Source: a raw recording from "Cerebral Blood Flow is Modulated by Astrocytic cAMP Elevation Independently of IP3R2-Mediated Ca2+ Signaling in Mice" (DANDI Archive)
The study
The authors ask whether a rise in cAMP in astrocytes, the cells that wrap brain vessels, changes vessel diameter in mouse cortex, and whether this needs calcium release through the IP3 receptor type 2. Elsewhere in the collection, astrocytes carry bPAC, an enzyme that makes cAMP under blue light; control mice, knockouts, startle and whisker stimulation serve as comparisons.

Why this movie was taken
It is one of several comparison recordings of 2 min whisker stimulation in control-group mice. Male C57BL/6J, 12 weeks, ketamine-xylazine anaesthesia; somatosensory cortex from above, one-photon macroscope. Albumin-mScarlet labels plasma, so surface vessels are bright; astrocytes, cAMP and calcium are not shown. Left: fluorescence. Right: smoothed change from the first 20 s (grey none, white brighter, black dimmer; -5% to +5%). Bright lines along both walls mean widening, dark lines narrowing; one bright and one dark wall means movement. Taken at 5 Hz, 10 raw frames averaged, about 2 s per frame, 0 to 318 s. Stimulus start is not stored. Small sideways shifts were corrected and broad brightness changes divided out; background bleaching can still brighten all vessels slowly and evenly. Scale not recorded; the picture may be rotated or mirrored.

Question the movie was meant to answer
Do the surface vessels change in diameter or brightness during the recording, and if so which ones, when and in which direction?

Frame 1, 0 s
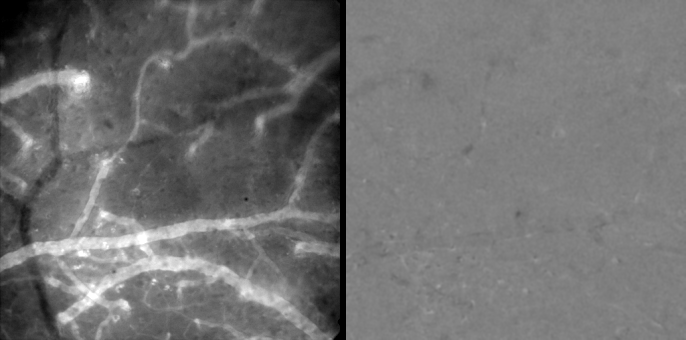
The mouse somatosensory cortex is supplied by a net of pial arteries on its surface. These send penetrating arterioles down to the capillaries, and venules carry the blood back up to surface veins. Albumin-mScarlet fills the plasma, so the frame outlines the lumens: two broad trunks run side by side, fed or drained by finer branches, and several branches end in blunt bright tips, probably where they dive into or rise out of the cortex. Artery and vein cannot be assigned safely from shape alone. The dark band crossing the trunks' left ends is probably an overlying structure that blocks light, such as thickened meninges or a bone edge; a perfused dural vessel should carry the label too.

Arteriolar smooth muscle sets the calibre. In other work, whisker deflection activates barrel cortex neurons, whose signals, with contributions from astrocytes and endothelium, relax that muscle and raise local flow; pial arterioles widened by about 6% to single-whisker stimulation (PMC8270975), and veins widen less and more slowly. This control recording asks how vessels behave during 2 min of whisker stimulation without bPAC-driven cAMP; ketamine-xylazine may blunt the response, as it does the barrel field potential in rats (PMC12051488).

For now the vessels sit at resting tone. The change map is almost even, with no paired lines along the walls. The faint dark patches, including one on the thin branch, are within baseline fluctuation, since this frame belongs to the reference period.

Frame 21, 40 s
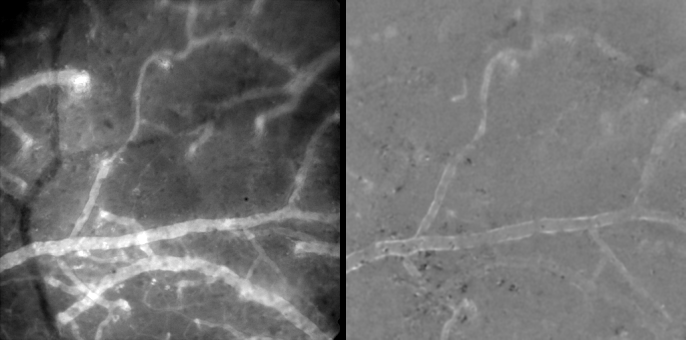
Smooth muscle of the upper trunk and its connected branches cycles between contraction and relaxation. The trunk is slightly narrow at 4 s, widens a little at 8 and 14 s, and is widest from 20 to 26 s, about 5% above its early calibre at 24 s, when bright lines run along both walls of the trunk, the straight side branch and the far branches. It widens again at 32 s, narrows by about 2% at 38 s with dark wall lines, and is about 4% wide at 40 s. Peaks about 8 s apart suggest vasomotion, reported near 0.1 Hz in mouse cortical arterioles (PMC11369082). An early whisker response is not excluded, because the stimulus start is unknown. The first swings lie in the reference period, so the map may understate them.

The lower trunk stays within 1% of its calibre, which argues against bleaching or a plasma-wide change. I can now tentatively revise my first note: the upper tree behaves like an artery, the lower trunk like a vein.

Separately, the fine arch above the upper trunk is plasma-rich at 6 to 8 s, loses that signal by 10 s and regains it briefly at 22 s. A thin vessel near the top is plasma-rich from 18 s to about 28 s. Red cells exclude labelled plasma, so these are probably brief changes in red-cell content; a short stall could explain them.

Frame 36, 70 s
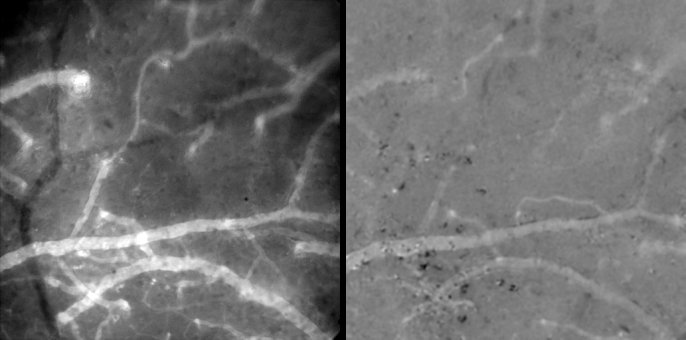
The upper arterial tree loses its extra width quickly: the paired wall lines are gone from most of the trunk and its straight branch by 44 s, and the tree stays within about 1% of resting calibre to 64 s. Smooth muscle has probably regained tone.

At 68 s one half of the trunk, the part that bears the straight branch, brightens abruptly with lines along both walls and is 2 to 3% wider, while the middle of the trunk narrows slightly by 70 s. Opposite changes in one vessel argue for local tone rather than bleaching. Three other control recordings in this collection also change abruptly at 66 s, so stimulation probably began about then, but its time is not recorded.

Under this, both trunks and later other large branches brighten slowly across their lumens, which fits background bleaching better than dilation.

Red-cell traffic changes separately in the fine vessels. Near the top, plasma fills a thin vessel from its lower end at 40 s to most of its length by 48 to 50 s, and it stays bright to 70 s. Such a slow front suggests a nearly stalled vessel with few red cells entering. The arch alternates: dark at 50 s, brighter at 54 to 56 s, dark at 60 s and bright from about 64 s to 70 s, suggesting intermittent red-cell entry.

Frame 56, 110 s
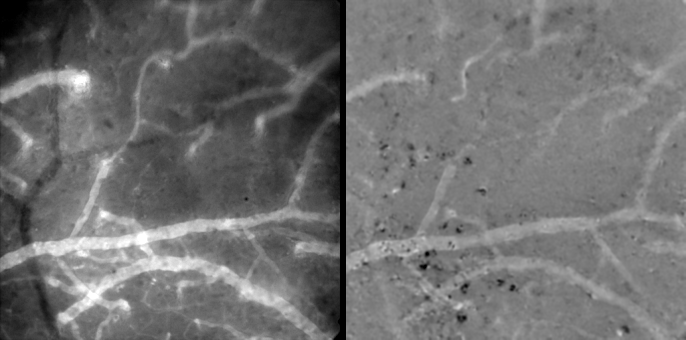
The upper arterial tree is now mildly and unevenly wider than at rest. The half of the trunk that stepped up at 68 s stays 3 to 4% wide, while the rest hovers near baseline until 88 s. At 90 to 92 s the whole tree widens, to about 5% in the trunk and 4% in the straight branch; set against 80 s, bright lines appear along both trunk walls, and the long thin vessel and its top and upper-right branches brighten with them. The trunk then keeps about 3% to 110 s. The lower trunk shows no widening, so shared plasma or bleaching cannot explain this. Smooth muscle has probably relaxed, in a weak whisker response, a slow vasomotor swing, or both. The slow filled-lumen brightening continues in all large vessels and probably still reflects background bleaching.

Red cells keep entering the fine vessels unevenly. The arch loses its plasma signal by 76 s, regains it from 84 s with a clear peak at 86 to 88 s, loses it at 92 s, brightens at 102 to 104 s and fades again by 106 s. Another thin vessel appears briefly at 84 s. The thin vessel near the top stays plasma-rich along its length, fainter in its upper stretch.

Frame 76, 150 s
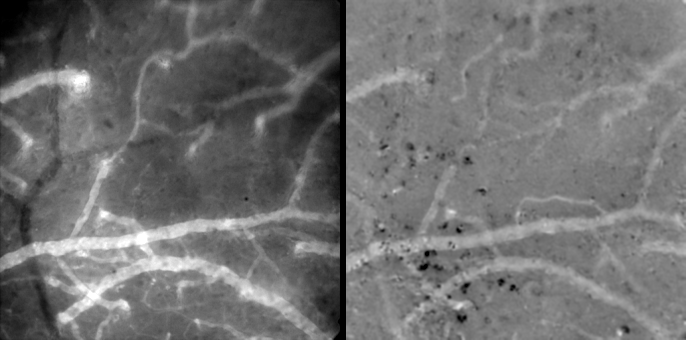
The upper arterial tree stays slightly relaxed and keeps cycling. The trunk is 4 to 5% above early calibre at 120 to 124 s, eases to about 2% near 132 s and rises again to almost 4% at 146 s; the straight branch swings with it. The lower trunk does not widen. The filled-lumen brightening, which continues in all large vessels, hides the wall lines in the change map and probably reflects bleaching. A weak prolonged response of arterial smooth muscle is therefore likely, though the change is barely larger than the spontaneous swings.

Red-cell traffic remains the most changeable feature. The arch is faintly plasma-bright at 116 s, gone at 118 to 124 s, bright from 126 to 138 s, gone at 140 to 146 s and bright again at 150 s, when it can be traced to its junction with the trunk. Its switching does not follow the trunk's calibre, so local red-cell partitioning or brief stalls probably drive it. A fine vessel beyond the lower trunk fills in the same periods, at 128 to 136 s and at 148 s, so the two may share a flow disturbance. The thin vessel near the top is most plasma-rich at 124 to 140 s, then dims in part, probably as some red cells re-enter.

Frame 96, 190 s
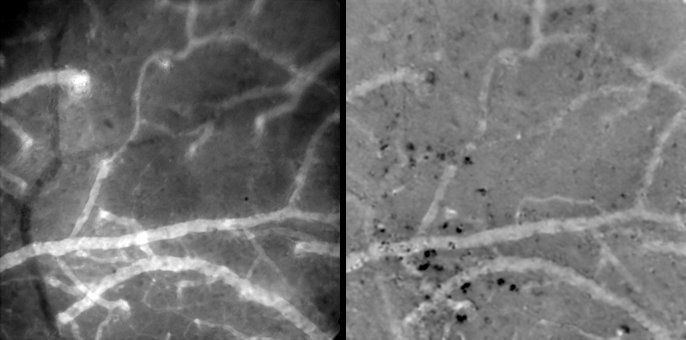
The upper arterial tree loses its mild widening near the end of this interval. The trunk stays 2 to 3% above early calibre to about 170 s, then narrows to baseline at 182 to 188 s, when both of its walls and those of the straight branch darken against the preceding frames; it recovers to about 2% by 190 s. The long thin vessel and its top branches follow, weak at 182 to 186 s and clear at 190 s, so their brightness tracks arterial calibre rather than plasma alone. The narrowing comes about 2 min after the step at 68 s, which would fit the end of stimulation, but a spontaneous swing could look the same. The lower trunk shows no such dip.

At the upper-right junction, the branch continuing the arterial tree is distinct by 190 s, while the broad vessel it meets does not brighten with it. They probably cross as separate vessels, perhaps artery and vein.

Red-cell traffic still switches locally: the arch empties of plasma at 154 s, refills at 156 to 158 s, lacks it from 162 to 184 s and regains it at 188 to 190 s, together with the fine vessel beyond the lower trunk. The thin vessel near the top stays plasma-rich to about 168 s and loses that signal by 172 to 176 s, probably as red cells re-enter.

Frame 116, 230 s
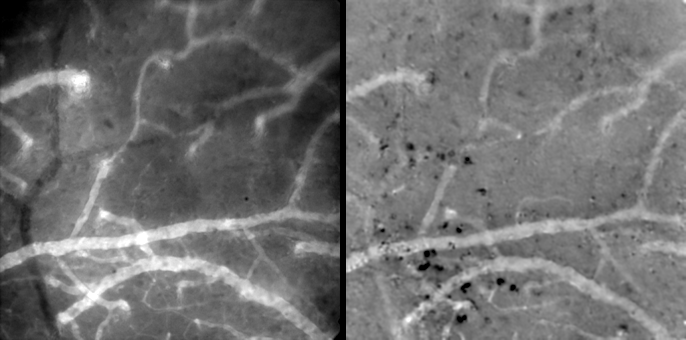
The upper arterial tree swings in calibre again. Its trunk widens to almost 4% above early calibre at 210 s, narrows to about 1% below it at 216 to 220 s and recovers by 228 s; set against 218 s, the 210 s frame shows bright lines along both walls of the trunk and straight branch. The long thin vessel and the branch crossing at the upper-right junction are strong at 210 s and weak at 216 s, so smooth muscle probably relaxes and contracts across the connected tree. The lower trunk does not take part.

At that junction the broad vessel, its hooked branch and the long curved branch do not follow these swings but brighten slowly, clearest by 216 to 230 s. This supports my reading that they cross the artery without joining it. The broad set is probably venous, with a rising plasma signal or bleaching rather than proven widening.

Red cells still distribute unevenly. The arch loses its plasma signal by 194 to 196 s, regains it from 206 to 214 s, loses it again at 220 to 226 s and partly returns at 230 s. The fine vessel beyond the lower trunk also fills on and off, most strongly at 230 s, probably through brief drops in red-cell entry.

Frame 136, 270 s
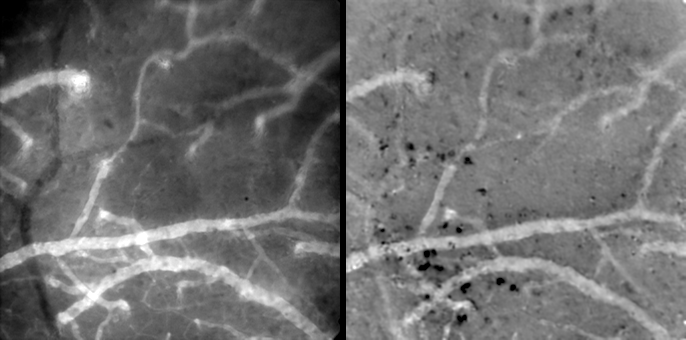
The upper arterial tree keeps cycling around its resting calibre, with no lasting dilation. Its trunk is about 4% wide at 234 s, back at baseline by 246 to 254 s, 3% wide at 256 s, about 1% narrow at 260 to 266 s and wider again by 270 s. Paired wall lines emerge when the wide frames are set against the narrow ones, and the straight branch, the long thin vessel and its top branches swing with the trunk. Smooth muscle is therefore probably driving connected vasomotion. The lower trunk shows only slow, even brightening, which fits bleaching. Neither the start nor the end of a whisker response can be recognised within this interval.

Red cells keep switching paths in the finest vessels. The arch is bright at 232 s, empty at 236 s, briefly refilled at 238 s, empty again at 242 to 246 s, and plasma-rich from 250 to 262 s; it dims at 264 s, returns at 268 s and is lost by 270 s. It stays filled while the trunk goes from narrow to wide to narrow, so trunk calibre alone does not set it, and local red-cell partitioning remains likely. The fine vessel beyond the lower trunk loses its plasma-rich signal by about 236 s and partly regains it at 258 to 260 s, probably as red-cell entry varies.

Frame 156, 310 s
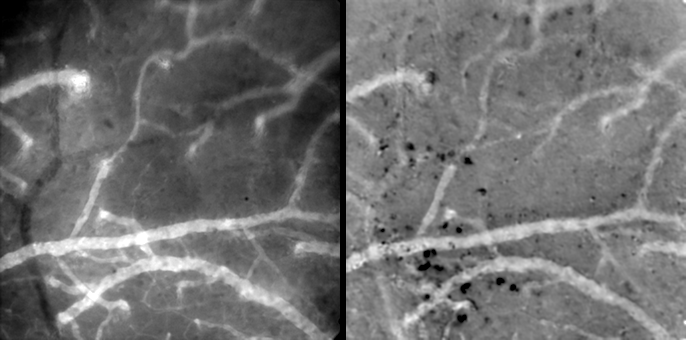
The upper arterial tree still shows small swings without sustained dilation or constriction. Its trunk peaks at 284 s, about 3 to 4% above early calibre and 2 to 3% above its width at 278 s, with bright lines along both walls and along the straight branch when the two are compared; it then stays within about 1 to 2.5%. Smooth muscle is probably continuing its vasomotion. The lower trunk and the broad upper-right vessels only brighten evenly, which still fits bleaching or a small plasma change better than dilation.

Red-cell traffic keeps switching in the finest vessels. The arch is plasma-rich at 274 to 280 s, loses that signal at 284 to 286 s and regains it at 288 to 290 s; it flickers at 294 to 298 s, is bright at 300 to 304 s and empty by 310 s. The fine vessel beyond the lower trunk also fills at 274 to 278 s and 286 to 290 s but not at 284 s. This softens my emphasis on purely local partitioning: a shared pressure or flow fluctuation may tip both, though the arch outlasts its partner after 290 s. The thin vessel near the top becomes plasma-rich again by about 278 s and stays so, probably with few red cells entering.

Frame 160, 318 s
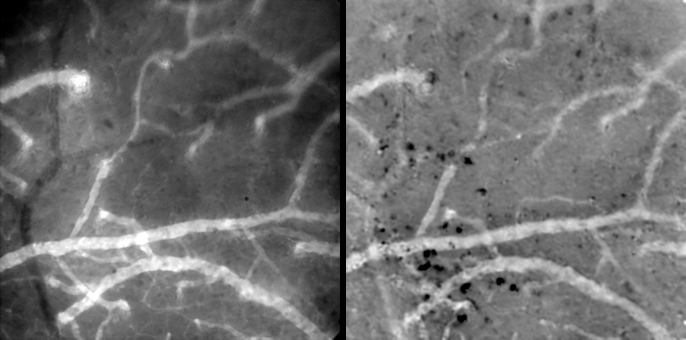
Red cells and plasma now alternate in the fine arch within seconds. The arch is plasma-rich along its length by 312 s, fading at 314 s, nearly gone at 316 s and filled again at 318 s. At 314 s its bright-tipped limb has lost most of its signal while the far stretch still shows it, and at 316 s a faint signal returns in that limb while the far stretch is empty. Plasma and red cells therefore seem to enter at the bright-tipped limb and move towards the other end. Over the whole recording, too, changes in that limb tend to come before those in the far stretch by about 2 s, the sampling step. Both ends lie against the upper trunk, so whether the trunk feeds the arch is still open.

Such quick refilling favours uneven red-cell entry at one end over a long stall. The thin vessel near the top stays plasma-rich.

The upper trunk varies by only 1 to 3% around early calibre, without clear paired wall lines, and the lower trunk and broad upper-right vessels remain evenly bright. The recording therefore ends with the arterial tree close to resting tone.

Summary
Pial arteries on the mouse cortex feed penetrating arterioles, and veins collect the returning blood. Arteriolar smooth muscle sets calibre, while fine branches share out red cells and plasma. Labelled plasma fills the lumens here, and red cells exclude it. The upper trunk and its connected branches change calibre together throughout, with paired wall lines: about 5% wide at 24 s, 2% narrow at 38 s, 4% wide at 40 s, and further peaks at 90 to 92, 120, 210, 234, 256 and 284 s. This is probably vasomotion, and it makes the upper tree likely arterial. The lower trunk and the broad upper-right vessels do not follow and are probably venous. From 68 s one half of the upper trunk, and by 88 s most of the tree, is on average 2 to 3% wider than at 44 to 64 s; this lasts with swings until the tree narrows at 182 to 188 s. All large vessels also brighten slowly across their lumens, which fits background bleaching. The fine arch above the upper trunk repeatedly gains and loses plasma signal, probably through uneven red-cell entry.

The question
Yes, in part. The upper trunk, straight side branch, long thin vessel and top branches swing together in width or brightness, by up to about 5%, during the whole recording, while the lower trunk shows no widening. The largest early widening, at 24 s, follows directly on the reference period, whose own swings may slightly bias the map. A modest, longer widening, about 2 to 3% in the trunk, runs from 68 to 88 s until about 180 s. Three other control recordings change abruptly at 66 s, and the trunk in one of them is slightly wide from about 70 to 188 s, so a weak 2 min whisker response is plausible. The stimulus time is not stored and the change is no larger than the spontaneous swings, so it cannot be proven. The lasting brightening of both trunks (frames at 70, 190, 270 and 318 s) is mostly not dilation. Fine vessels brighten and dim individually, most clearly the arch: bright at 70, 190 and 318 s, absent at 270 s.

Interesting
1. The fine arch switches about 20 times between plasma-rich and red-cell-rich states, sometimes within about 2 s (310 to 318 s), without following the trunk's calibre. Changes start at its bright-tipped limb and reach the other end later, which gives a probable flow direction. Uneven red-cell partitioning at that end could explain the switching; the switching is clear, the cause moderately likely. Labelled red cells and fast line scans would show entry, speed and direction.

2. The fine vessel beyond the lower trunk often fills with the arch (128 to 136, 188, 230, 276 and 290 s), and both lack signal at 284 s. The link is weak but stronger than chance would give. A shared pressure or flow swing might tip both; confidence is low because they also diverge. Longer recordings with blood pressure and respiration would allow a stricter test.

3. At the upper-right crossing, the branch continuing the upper tree brightens with the trunk's widening (strong at 190 and 210 s, weak at 216 s), while the broad, hooked set only brightens slowly (clearer at 216 to 230 s, still bright at 270 and 318 s). They are probably an artery and a vein crossing without joining. Confidence is high for separate behaviour and moderate for their identities; a depth stack with smooth-muscle labelling and flow direction would test it.

